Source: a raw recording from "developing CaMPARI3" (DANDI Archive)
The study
CaMPARI is a fluorescent calcium sensor that violet light converts permanently from green to red while calcium is high. It also dims reversibly on binding calcium, opposite in sign to GCaMP. Candidate variants and CaMPARI1 were expressed in mice with viral vectors and compared by two-photon imaging of living visual cortex.

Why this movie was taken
One of many recordings comparing variants. Living mouse phpV18-3 expresses CaMPARI1 variant 18 after retro-orbital injection of a PHP.N-capsid virus. It was recorded during visual stimulation (type and timing not stored), 140 µm deep by the recording's name, excitation 950 nm. Left: fluorescence, darker when calcium rises. Right: same area, fall below each pixel's 85th percentile in this clip, in noise units (1 black, 10 white), so dimming is white. The clip runs 0 to 59.6 s, 150 frames about 0.4 s apart, each averaging 12 raw frames, smoothed in time and space. It is a 172x172 px crop of a 512x512 field, enlarged 2-fold; crop and excerpt were placed using the authors' traces, so not a random sample. Scale unknown. Motion and bleaching are uncorrected; faint flickering mottle is noise, and tissue movement, bleaching, stray light or vessel shadows can also show.

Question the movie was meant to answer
Does this variant's fluorescence change during visual stimulation, and if so where and when?

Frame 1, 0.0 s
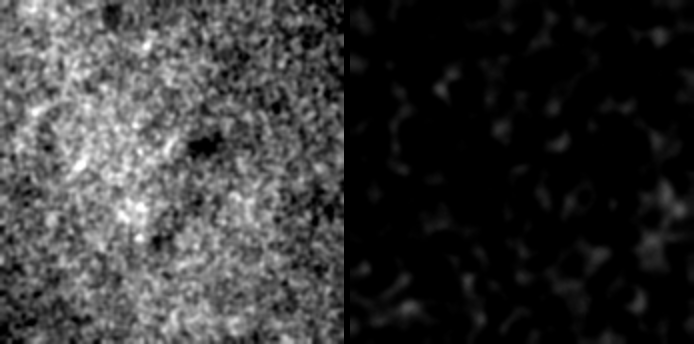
This is upper cortex in a living mouse, about 140 µm down, probably layer 2/3, where cell bodies sit in a dense felt of dendrites, axons and synapses threaded by capillaries. The virus, injected into the blood, has delivered CaMPARI1 variant 18 to this tissue. When neurons fire or receive strong input, calcium enters through voltage-gated channels and synaptic receptors, and pumps and exchangers then clear it. In CaMPARI, calcium makes calmodulin grip its partner peptide, which alters the attached Eos-derived fluorophore and dims it until calcium falls again. Active structures should therefore darken and then recover, and the experiment asks whether visual input drives this.

At this moment the tissue looks close to its resting, low-calcium state: the dimming map is nearly black, with only faint scattered patches no clearer than noise. The sensor glow is diffuse and grainy, as expected of neuropil, with a few short bright streaks that may be processes. No cell body is clearly outlined. The sharply dark, elongated gap near the middle does not appear as dimming, so it is probably a structure lacking sensor, such as a vessel lumen or unlabelled cell body, rather than an active neuron. Because the map compares each pixel only with its own brighter moments, it cannot give absolute calcium levels.

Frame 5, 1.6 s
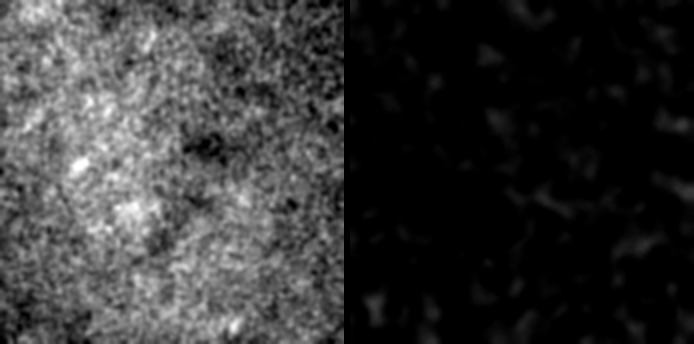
The neuropil stays near its resting calcium level, with no coordinated dimming over these 1.6 s. If a stimulus was on, it has not yet driven a calcium rise large enough for this variant to report. Layer 2/3 neurons typically fire sparsely, so isolated spikes or weak synaptic inputs could still be passing unseen beneath the noise. The faint patches on the dimming map mostly fade or shift. A thin curved one below and beside the central gap lasts about a second, but it is no stronger than the rest, and smoothing in time alone could prolong it, so I would not call it an active dendrite.

The central gap stays dark without registering as dimming, which supports a structure lacking sensor, though its ragged edge still cannot separate vessel from unlabelled soma. The brightest short streak to its left also persists, so it is a real structure, probably a sensor-rich process or an autofluorescent granule.

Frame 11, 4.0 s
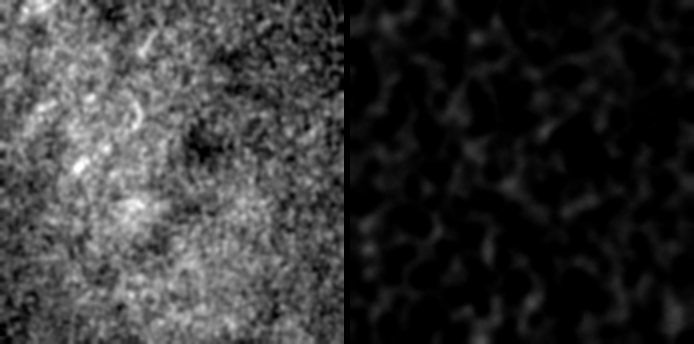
The neuropil as a whole dims slightly, by about 2%, and this could be weak synaptic calcium shared across the tissue or simply a small change in overall brightness. The dimming map is at its quietest at 2.0 to 2.4 s. From about 3.2 s a faint web spreads across nearly the whole field and is densest at 4.0 s, with no cell or process standing out. Calcium entering one neuron would dim a soma or a branch, whereas a change this even needs many synapses acting together, or none.

The tissue does not measurably slide sideways over these seconds. A thin curved structure up and left of the central gap sharpens at the same time, and the brightest streak keeps its place. The curve may be a bending neurite or part of a soma's rim, but structures this faint rise and sink in the noise, so its sharpening is weak evidence for a shift in depth.

A broad calcium rise in the neuropil remains possible. Repetition locked to a stimulus would support it.

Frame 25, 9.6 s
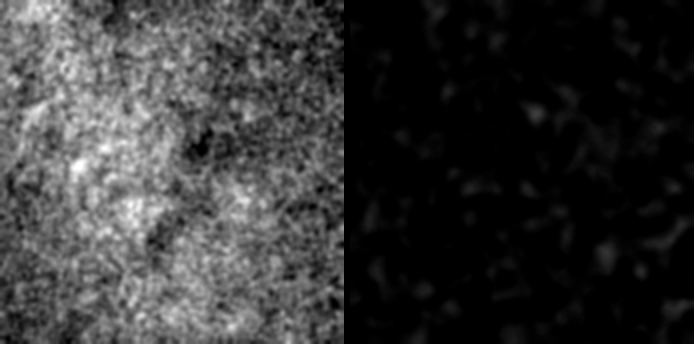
The neuropil returns to its quiet, near-resting state, and its way of returning does not tell synaptic calcium from a change in overall brightness. The faint web thins by 4.8 s and is mostly gone by 6.0 s, as the mean signal climbs back. Calcium clearance by pumps and exchangers could restore the glow over a second or two, and so could a recovering light level. The tissue stays in register throughout, so a sideways movement is not the cause, although a small shift in depth cannot be excluded.

From 6.0 to 9.6 s only small, shifting patches remain on the dimming map, none holding the shape of a soma or dendrite. Any spiking or synaptic input here is therefore too sparse or weak for this variant to report above noise.

A dim strip below the central gap, slanting down and left, is clear by 9.6 s without matching dimming. It probably lacks sensor, as a capillary or the shadow of a vessel above would. Tissue of ordinary brightness lies between the strip and the gap, so the two need not be one vessel.

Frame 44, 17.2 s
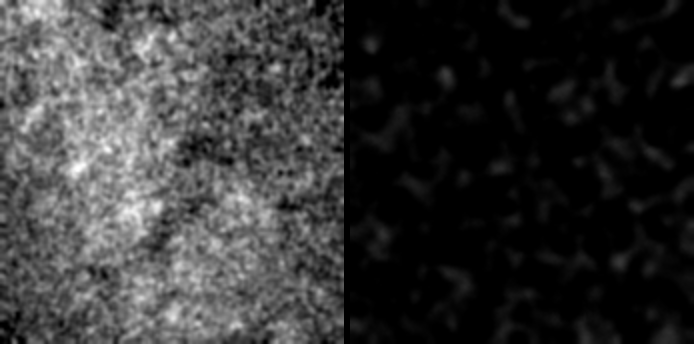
The neuropil stays close to its resting calcium level, with no local response this variant can report. A faint web of dimming is denser from about 13.2 to 16.0 s than at 9.6 s, but its strands rearrange between moments and none keeps the shape of a soma or dendrite. It follows a fall of about 1% in the brightness of the whole field, so weak shared synaptic calcium or a change in light level explains it equally well.

An arc left of the gap, probably a neurite or the rim of a cell, is a lasting structure: it looks clear at some moments and faint at others, with no matching dimming, as a weakly labelled process would when noise rides on it.

The brightest streak also persists throughout, as a stable sensor-rich or autofluorescent structure would. The central gap and the strip below it keep their places too. The strip's narrow, slanting form suits a capillary or an overlying vessel's shadow. The gap is a separate, broad ellipse, so it could equally be an unlabelled soma or a vessel cut across.

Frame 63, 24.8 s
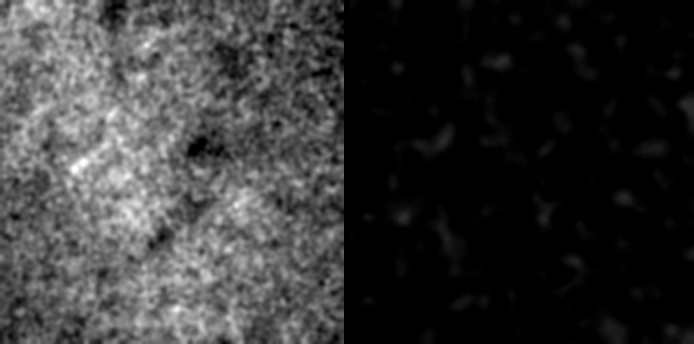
The neuropil still shows no calcium response that stands clear of noise. A faint, field-wide web of dimming is denser from 19.6 to about 23.2 s and has thinned by 24.8 s, when the map is among the quietest so far, while the central gap and the strip below it hold their places. That is the pattern a weak, shared synaptic calcium rise would give, but the strands rearrange from moment to moment and none follows a neurite or soma. The whole field loses about 1% of its brightness over the same seconds, and a change in light level would look the same, so I would not count it as activity. The return to a quiet map argues against bleaching as its main cause, since bleaching would accumulate.

The brightest streak reads as a longer, straight line by 23.6 to 24.8 s. Averaged over the movie so far, it is a compact spot with a fainter tail slanting toward upper tissue, so a sensor-filled neurite carrying a varicosity is the likelier reading, though a granule beside a neurite remains possible. Calcium entry would dim it, and no matching dimming appears along it.

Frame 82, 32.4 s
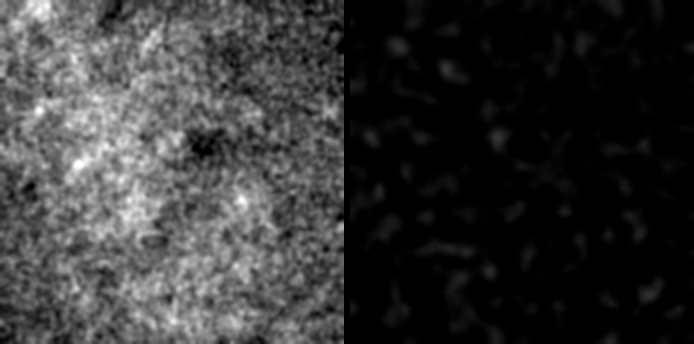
The neuropil still gives no calcium response that this variant can report above noise. The faint web of dimming thickens only slightly at 26.0 s, to the level usual for this tissue, and is sparse again by 28.8 s. A short, thin line of dimming below and left of the gap at 32.4 s has the shape of a process, but it is no stronger than its surroundings and has no precursor at 31.2 s, so I would not call it an active dendrite.

The brightest streak looks compact at 31.2 s and longer again by 32.4 s. These changes are no larger than the noise at such a faint structure, so they fit one lasting varicosity with a thin process, or a granule beside one. The curved structure farther left is clearest at 27.2 s. A bright patch beside the strip looks nearly round at 26.0 s and ragged soon after. It is also a lasting structure, possibly a sensor-filled soma slightly out of focus, and it shows no distinct dimming.

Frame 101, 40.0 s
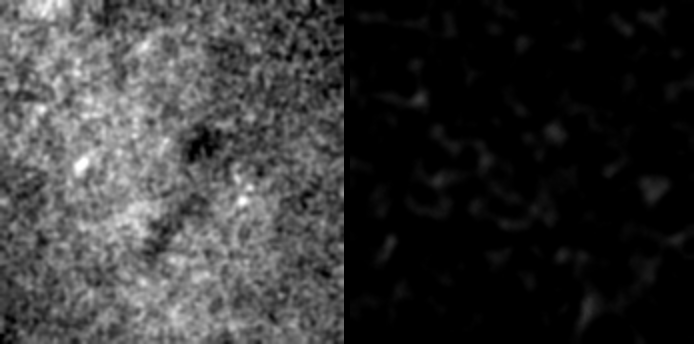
A small piece of tissue well below and slightly right of the central gap begins the clearest candidate calcium response so far, while the neuropil as a whole shows none. Its sensor signal starts to sink at about 34 s, shows on the dimming map from about 35 s, and from 36.8 s stays low in one place to 40.0 s, narrowing to a wedge. No other area has held its dimming this long. Calcium entering a soma or a knot of dendrites faster than pumps remove it would do this, through repeated firing or sustained input. The slow onset, over several seconds, is unlike a single burst of spikes. The tissue stays in register, so sideways movement is unlikely, but a small local shift in depth could still dim it, and no cell is outlined there.

The wider web is denser near 35 to 37.6 s and thins by 38.8 s, so the patch outlives it.

The gap and the strip below it keep their places and their separation. The brightest structure stays mainly a compact spot, as a varicosity or granule would, without sustained dimming.

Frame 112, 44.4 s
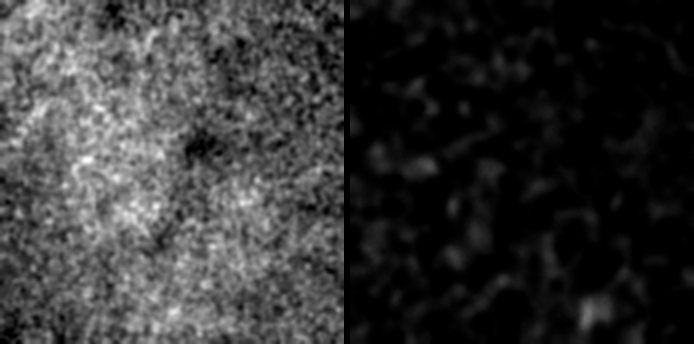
The tissue well below and slightly right of the central gap deepens its candidate calcium response. Its dimming never clears between 40.0 and 41.6 s, then builds from 42.0 s to a peak at 43.6 s, about 9% below its earlier signal, and eases partly by 44.4 s. This second, steeper fall on top of a dimming already several seconds old would suit renewed firing or input arriving before the first calcium had been cleared. At its strongest the patch is compact, as a soma slightly out of focus or a cluster of dendrites would be, and it is by far the strongest dimming yet seen here. Without stimulus timing I cannot link it to vision.

Movement is a weaker rival. The field does not slide by any measurable amount, and no brightening flanks the patch, as it would if a bright structure had slipped sideways. A local change in depth is not excluded. A small ring at the upper left, perhaps a sensor-filled soma rim around its nucleus, shows at 42.4 to 42.8 s and then fades.

The brightest streak weakens near 44.0 s amid a denser field-wide web, but this is within its usual noise, so I would not read it as calcium in a neurite.

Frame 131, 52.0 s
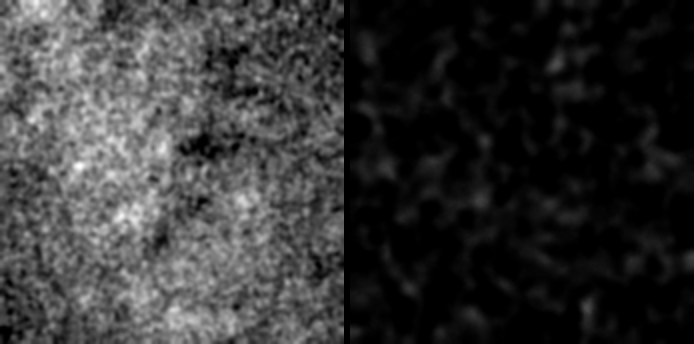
The candidate response in the tissue well below the central gap dips once more, then subsides gradually, as expected if pumps and exchangers are clearing calcium from a soma or cluster of dendrites. After easing at 44.4 s it falls nearly as far again at 45.2 s, and the two dips suggest repeated input. By 47 to 48.4 s it has regained more than half of its lost brightness, then holds a faint, steady deficit in the same place to 52.0 s. Purified CaMPARI1 releases calcium at 0.29 per second, a half-time of about 2.4 s (PMC6202339), so the sensor itself could set the early recovery if this variant is alike. The slower remainder suggests some calcium entry continuing, or a slight local shift. Bleaching would not recover.

The response outlasts the wider web, which begins to thin after 45.6 s, so a brief field-wide change cannot explain it.

The bright varicosity or granule is compact at 45.6 to 46.8 s, fainter near 48.0 s and clear again by 50.8 s. These swings stay within noise, although fine structure is slightly softer across the field near 48 s, so a small focus drift is possible.

By 52.0 s the web thickens again without following any structure.

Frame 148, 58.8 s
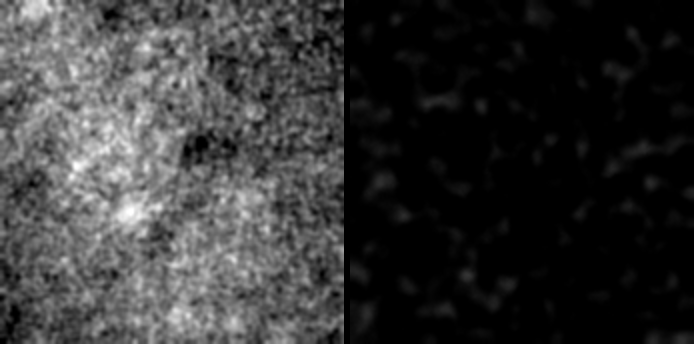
The neuropil stays close to its resting calcium level, and the candidate response well below the central gap finishes recovering without a second episode. A faint deficit lingers there, wavering within the shifting web, until about 57 s, and its brightness is back at its earlier level by about 58 s. From first fall to full recovery, the tissue was dimmed for more than 20 s. Full recovery rules out bleaching as its cause, and suits a slow return to resting calcium or of the tissue to its earlier depth.

The field-wide web is denser from 51.6 to 53.2 s and again from 55.2 to 58.0 s, then sparse at 58.8 s, without following any structure.

At 56.4 to 56.8 s a short row of dimming crosses tissue below and left of the gap, at the edge of the bright patch beside the strip, then breaks up by 57.6 s. Brief calcium entry could do this, but it is barely stronger than flicker elsewhere. The patch itself is brightest at 58.8 s, which keeps a sensor-filled soma possible.

The varicosity or granule extends into an oblique line toward upper tissue at 54.4 to 55.2 s and is compact by 57.6 s, without matching dimming.

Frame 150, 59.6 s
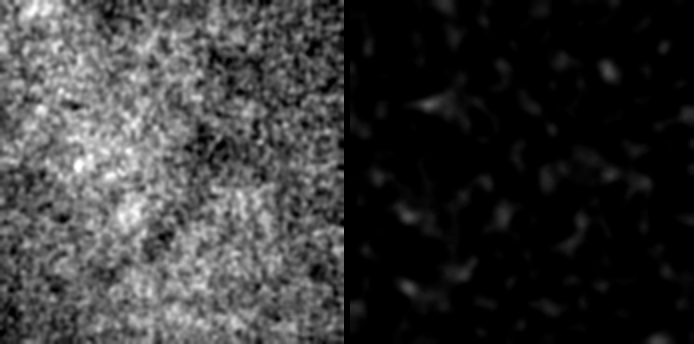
The neuropil shows no convincing calcium response in these last 0.8 s. One small area up and left of the central gap dims progressively, from a faint bar at 58.8 s to a brighter wedge at 59.6 s, and a short dark sliver appears there in the sensor signal from 59.2 s. Calcium entering a short stretch of dendrite could do this. However, unrelated patches strengthen across the field at 59.6 s as the whole image turns grainier, probably because time smoothing has fewer frames to average at the clip's end. The clip also stops before any recovery could be seen.

The bright patch beside the strip and the varicosity or granule both remain, with outlines roughened by the same noise.

Over the minute, this area gives one candidate response, beginning near 34 s, deepest at 43.6 s and gone by about 58 s, and nothing that can be tied to vision. Sparse firing would fit, since only about half of the neurons at the top of layer 2/3 respond to gratings in other recordings (PMC7092962). So would weak sensor labelling in this patch of tissue.

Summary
CaMPARI1 variant 18 reports neuronal calcium by dimming. Firing or synaptic input lets calcium in, calmodulin grips its partner peptide and the fluorophore darkens, then pumps and exchangers clear the calcium and brightness recovers. In this upper visual cortex the sensor glow is mostly diffuse, as expected of neuropil, with few possible cell outlines.

For most of the minute the tissue stays near its own quiet baseline. Weak webs of dimming come and go (about 3.6 to 4.4, 13.6 to 16.0, 19.6 to 23.2, 43.6 to 45.6, 51.6 to 53.2 and 55.2 to 58.0 s). They follow changes of 1 to 2% in the brightness of the whole field and no structure, so shared synaptic calcium cannot be told from a change in light level. One patch well below the central gap behaves differently. It starts to dim near 34 s, holds from 37 s, deepens from 42 s to a minimum at 43.6 s with a second dip at 45.2 s, regains over half by about 48 s and is fully recovered by about 58 s. A wedge up and left of the gap at 59.6 s has no visible recovery and appears as the image turns grainier.

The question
The movie answers partly. It shows no convincing change across the neuropil, but one place does change: a compact patch below and slightly right of the central gap, which dims by about 9%. It is roughly twice as strong on the dimming map as any other local event and stays dim without a break for over 11 s, where other areas manage about 3 s. It keeps its place, the tissue does not slide measurably, and no brightening flanks it. This makes a local calcium rise the best reading, with moderate confidence. A local shift in depth is not excluded, and no cell is outlined. That is a weak objection, since in another mouse with this variant a round, soma-sized patch with little outline dims by about 15% within 1 to 2 s and recovers some 6 s after its onset. The present event is weaker and much slower to build.

Stimulus timing is missing, so nothing can be tied to vision. The excerpt was also chosen to include a dip, so it cannot show how often such events occur. Variant 18 clearly can report events elsewhere, so the quiet here more likely reflects sparse firing or weak labelling than a sensor that does not respond.

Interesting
1. The candidate dimming lasts more than 20 s overall, far longer than a single spike's calcium transient in other cortical recordings. Slow calcium release can explain part of it: purified CaMPARI1 has a half-time of about 2.4 s (PMC6202339). It cannot explain the slow onset or the long tail. Repeated firing, sustained synaptic input, an astrocyte if the virus reached one, or a slow local shift could. Repeated stimulus trials, a depth-tracking reference and a cell-type marker would test it.

2. The central gap and the oblique strip below it stay dark throughout without matching dimming, and tissue of ordinary brightness separates them. The strip is probably a capillary or the shadow of a vessel above. The gap is a broad ellipse, so an unlabelled soma and a vessel cut across are about equally likely. Fluorescent dextran in the blood and a depth stack would decide.

3. A bright spot left of the gap persists throughout with a fainter oblique tail, and its apparent changes of shape are no larger than noise. A varicosity on a neurite is likely, with an autofluorescent granule such as lipofuscin possible. That it is a real structure is fairly secure. Its emission spectrum and a fine depth stack would separate these, since granules usually emit broadly and do not follow calcium.

